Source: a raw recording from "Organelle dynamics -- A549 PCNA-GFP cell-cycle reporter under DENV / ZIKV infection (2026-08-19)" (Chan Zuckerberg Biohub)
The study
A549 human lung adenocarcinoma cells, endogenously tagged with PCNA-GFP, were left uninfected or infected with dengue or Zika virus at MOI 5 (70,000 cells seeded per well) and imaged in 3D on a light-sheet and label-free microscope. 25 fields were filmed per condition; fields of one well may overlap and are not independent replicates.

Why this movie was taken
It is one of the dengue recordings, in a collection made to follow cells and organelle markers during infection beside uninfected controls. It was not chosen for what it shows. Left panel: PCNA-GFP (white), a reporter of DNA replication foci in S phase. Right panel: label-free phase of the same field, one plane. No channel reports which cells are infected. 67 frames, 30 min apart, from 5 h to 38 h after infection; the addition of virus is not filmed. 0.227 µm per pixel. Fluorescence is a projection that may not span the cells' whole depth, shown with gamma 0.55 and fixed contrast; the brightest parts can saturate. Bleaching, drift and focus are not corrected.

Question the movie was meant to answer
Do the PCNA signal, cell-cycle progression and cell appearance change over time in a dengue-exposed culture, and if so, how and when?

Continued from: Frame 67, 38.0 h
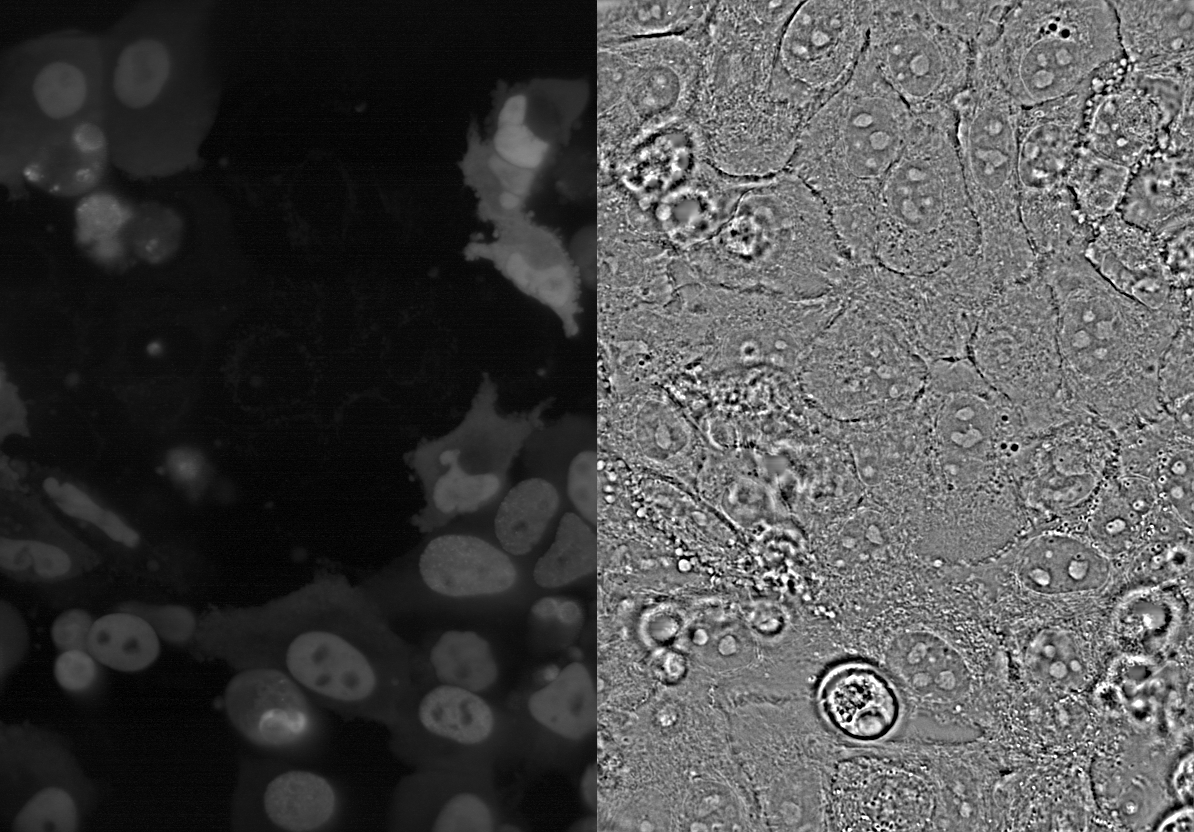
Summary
PCNA is loaded at replication forks during S phase, released into the nucleoplasm when replication ends, and spread through the cell when the nuclear envelope breaks down. At 5 h the cells cycled asynchronously, with about eight labelled nuclei replicating. By 7 h, some nuclei were entering S phase and others finishing it, and three cells had divided. Early daughters usually rebuilt nuclear PCNA over 1–3 h, probably by import, but a pair born at 28.5 h took 6 h or more. Where both ends were seen, G2 lasted about 1–3.5 h, while S phase ranged from about 9 h to 21 h.

Clear apoptosis-like deaths appeared from about 14–16 h and continued to the end. Cells became grape-like clusters, and some later swelled into round bodies that drifted. A labelled cell still divided by 28.5 h, and unlabelled cells divided after 34 h. Vacuoles appeared around 32 h. By 38 h, labelled nuclei were mostly smooth or faintly speckled, with no bright late-S patterns.

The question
The movie answers partly. PCNA signal, cycle progression and appearance all change. Bright replicating nuclei fall from about eight at 5–11 h to about five at 21–25 h, three at 29 h and none clearly at 38 h. Deaths accumulate from about 14 h. Mitoses around 28.5 h and 34 h argue against a complete block, so fewer cells may be entering or sustaining S phase. Bleaching is an unlikely cause, because persistently smooth nuclei keep their brightness.

Three uninfected fields seen for comparison still hold about four or five clearly replicating nuclei each at 38 h, some with coarse foci. They show none or one rounded dead body, and no foamy vacuolated cells in the frames viewed. Two other dengue fields, like this one, collect many dead bodies; one has vacuolated cells, and one loses its bright foci. This links late death, and less firmly the loss of replication, to the dengue-exposed well. One well per condition, different crowding and no infection marker still prevent assigning either to virus in any cell. Long S phases are not specific: an uninfected nucleus replicated for about 25 h, then divided.

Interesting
1. Daughters of one mother differ. Of two central nuclei born at about 6–6.5 h, the upper loads PCNA at 21.5 h, after about 15 h of G1, while the lower stays smooth to 38 h. Both daughters of the first upper-left division also stay smooth for over 31 h. I am confident of the tracks but not of the cause, which could be quiescence, crowding, light stress or infection. p21 and CDK2 reporters with dengue NS3 staining would separate these.

2. Some S phases fade without a late stage. The upper central daughter loads strongly for only about 5 h, and the right-border pair from 12 h to about 21 h. All three then keep faint grain without coarse clusters or division to 38 h. The large lower nucleus loses most clamps by 26.5 h, keeps dwindling points and dies at 36 h. Two nuclei followed in an uninfected field did reach coarse late-S patterns. Slowed or incomplete replication is possible; cell-cycle proteins including CDK2, CDK4, cyclin B1 and PLK1 fall in dengue-infected A549 cells at 28 h [PMC3966871]. My confidence is moderate. EdU pulses, DNA content, RPA and γH2AX would test it.

3. Crescent or indented nuclei lie beside rounded PCNA-poor masses late in the movie, but similar shapes are already present near the upper right border at 5 and 11.5 h. They are therefore not necessarily a late viral effect. They could be organelle-rich cytoplasm, vacuoles, overlapping cells or engulfed cells; my confidence in any one is low. Membrane, ER and lysosome dyes with 3D imaging, plus dengue NS3 staining and uninfected controls, would distinguish them.

